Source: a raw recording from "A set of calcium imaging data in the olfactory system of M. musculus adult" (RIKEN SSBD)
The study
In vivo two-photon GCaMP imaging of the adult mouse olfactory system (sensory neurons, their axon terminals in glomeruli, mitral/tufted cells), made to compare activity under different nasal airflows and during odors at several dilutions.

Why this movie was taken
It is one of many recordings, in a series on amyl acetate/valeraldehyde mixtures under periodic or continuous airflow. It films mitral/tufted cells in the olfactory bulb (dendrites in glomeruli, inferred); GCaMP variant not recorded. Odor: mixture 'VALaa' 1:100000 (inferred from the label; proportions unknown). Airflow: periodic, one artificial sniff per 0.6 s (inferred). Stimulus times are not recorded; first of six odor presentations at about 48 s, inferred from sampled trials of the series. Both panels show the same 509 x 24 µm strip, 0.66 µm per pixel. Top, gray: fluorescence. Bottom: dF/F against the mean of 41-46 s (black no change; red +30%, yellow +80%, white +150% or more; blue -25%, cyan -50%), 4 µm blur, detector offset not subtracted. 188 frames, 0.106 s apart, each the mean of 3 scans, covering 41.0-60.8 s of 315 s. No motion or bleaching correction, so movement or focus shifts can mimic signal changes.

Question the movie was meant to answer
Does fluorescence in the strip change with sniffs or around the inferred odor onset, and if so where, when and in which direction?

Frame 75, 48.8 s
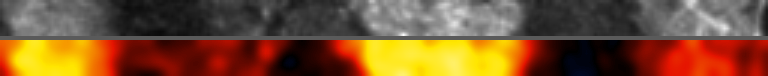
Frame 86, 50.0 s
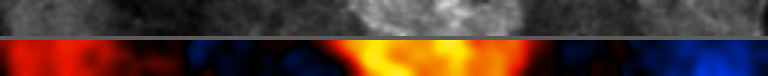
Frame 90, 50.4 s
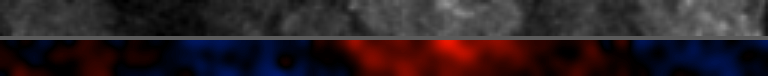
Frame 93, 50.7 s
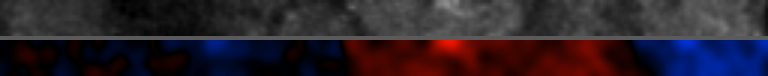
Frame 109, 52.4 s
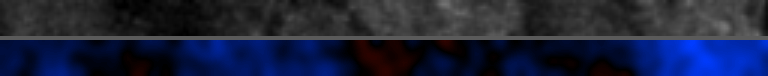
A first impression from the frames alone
A weakly odor-excited glomerulus drops below its clean-air level for about 2-3 s after the odor while the mid-strip glomerulus stays slightly high. Seen: the last patch rises to about 65% and then 35-40% above its mean, is about 10% below it by 50.0 s, and then shows successive deeper troughs and peaks of only about 4% until past 52.4 s. The kymograph of this patch shows the change at once after the second odor pulse. The mid-strip patch is still above its mean in the same frames, so a general dimming of the strip does not explain it. By the earlier notes, the same dip occurs in companion recordings, including those with continuous airflow. Inference: lateral inhibition from the strongly driven glomeruli, adaptation of sensory axons, or an intrinsic after-hyperpolarization could each cause it. Peaks recover by 54.6 s but are small again later, so slow bleaching or drift overlaps with the dip.

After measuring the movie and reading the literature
Glomerulus dips below baseline after brief odor excitation
After a short odor pulse that first excites it, one smell-processing unit in the mouse olfactory bulb falls about 5-12% below its expected clean-air level for roughly two to three seconds, in four recordings of one field, though slow drift blurs the size of the dip and its cause is untested.

What cannot be tested comes first: the cause. No sensory-axon imaging, receptor block, reference channel or further presentations are in these files, so only the dip itself is judged.

A glomerulus at the end of the strip (G6) is excited by odor and then falls below its clean-air level. In the main movie it reaches +101% and +56%, and its next six sniff peaks are only -3 to +13%. The mean 1.4-3.2 s after onset is -11.0%. Slow decline accounts for some of this: removing a line leaves -7.5%, and measuring against the late level leaves -4.8%. Detrended, the dip fades over about 2-3 s. The mid-strip glomerulus is raised meanwhile.

The dip exceeds control windows in 4 of 4 movies after linear drift removal. By a stricter test, below every late window, it passes in 3 of 4; AAval continuous fails. All four show one glomerulus in one field, so nothing is claimed for other glomeruli or animals. Among other patches only G2, in the main movie, passes the first test (1 of 20).

Could processing have made it? Averaging three scans and blurring cannot make a seconds-long fall, and the gray panel shows it without the color scaling. The short 41-61 s excerpt does matter, because drift must be estimated from few seconds on either side; percentages also depend on an unsubtracted offset. Lateral shift is at most 0.1 pixel. Sharpness falls in three movies but to the value of ordinary dim sniff frames; an axial shift is unlikely, not excluded.

For cause, G6 already weakens between the two odor peaks in 4 of 4 movies. Its sniff amplitude then falls to 0.84 and 0.82 in the two periodic movies and recovers. This is neither specific to G6, since the other odor-excited patches also fall, nor much more than its lower mean predicts. One sniff peak nearly vanishes in AAval periodic, a single event. Adaptation of sensory drive fits these facts best, but G3 weakens without dipping, and G6 troughs deepen too. Lateral inhibition is less favored because the dip does not scale with the G4 tail across movies and intervening G5 is not suppressed. Inhibition within the glomerulus or after-hyperpolarization remains open.

The source paper was not available. The nearest paper opened, PMC8059884, already describes biphasic glomerular responses and suppression accompanied by reduced glutamate. What is left as new is modest: a 2-3 s dip in clean air after a brief odor, in one glomerulus. The next test is the remaining five presentations of each recording.

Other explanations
1. Lateral inhibition from strongly driven G4/G1 (about 25%; no blocker test possible). For: the dip overlaps G4's tail; in periodic flow the movie with the larger G4 tail has the larger dip. Against: across all 4 movies it does not scale (G4 +22 and +24 with dips of only -5.6 and -5.0 in continuous flow), and G5, between them, is raised or flat.
2. Intrinsic after-hyperpolarization or inhibition inside the glomerulus (about 20%). Fits; cannot be separated.
3. Slow drift or bleaching, or a lasting step at the odor: explains the late -2 to -7% level. Against the late level the excess is only -4.8, -9.5, -2.7, -4.3%, and in AAval continuous it is within late variation. As sole cause about 10%.
4. Axial focus shift (about 8%): no reference channel. G6 sharpness in the dip falls below ordinary 1.8-s windows in 3 of 4 movies, but equals that of ordinary dim sniff troughs (main 0.0792 vs 0.0798; AAval periodic 0.0778 vs 0.0778), so it follows brightness. The spatial-pattern test did not discriminate: dip pattern matches sniff activity (r 0.87, 0.85, 0.71, but 0.24 in VALaa continuous), and that pattern itself follows brightness.
5. Lateral motion or display scaling: rejected.

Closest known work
PMC8059884 (opened), the nearest: glutamate onto mitral/tufted dendrites and their calcium; biphasic excitatory and suppressive glutamate responses in 3.5% of glomerulus-odor pairs; suppressive calcium responses nearly always came with less glutamate, attributed possibly to sensory adaptation, receptor inhibition or lost external-tufted drive. Same: excitation plus suppression below baseline in glomeruli. Differs, and what is left as new: their suppression was measured from odor onset to 0.5 s after offset; here it lasts 2-3 s into clean air, in one glomerulus.
PMC6597857 (opened): rare inhalation-linked suppression of mitral/tufted cells under artificial inhalation. Differs: within each inhalation, single cells.
PMC11908152 (opened): excitation in some mitral/tufted glomeruli goes with suppression in others. Differs: concentration series, awake.
PMC4585128 (opened): 30 s odor lowers later odor responses, mainly peripheral. Differs: minutes; no sub-baseline dip in the passages read.
PMC3578271 (opened): OFF and inhibited juxtaglomerular cells. Differs: cell type.
PMC3610170 (opened): habituating mitral/tufted responses across sniffs; no post-odor dip in the passages read.
PMC13116878 (opened): basal glomerular activity depends on airflow, so there is activity to lose.
PMC4463813 (not opened, abstract only): mitral-cell after-hyperpolarization has potassium and recurrent synaptic parts.

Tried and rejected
Saturation, duplicate frames, lateral shift, linear, quadratic and late-level baselines, shifted windows, neighboring patches, column-by-column dip, sniff phase. G6 phase moved by under 10 degrees. An uncorrected amplitude fit (21 to 15 and 20 to 10%) overstated the loss; with curvature removed it is 20.5 to 17.2 and 20.1 to 16.5%. Scaling of the dip with the G4 tail failed across four movies. A spatial-pattern focus test was uninformative. A first registration script crashed and was replaced.

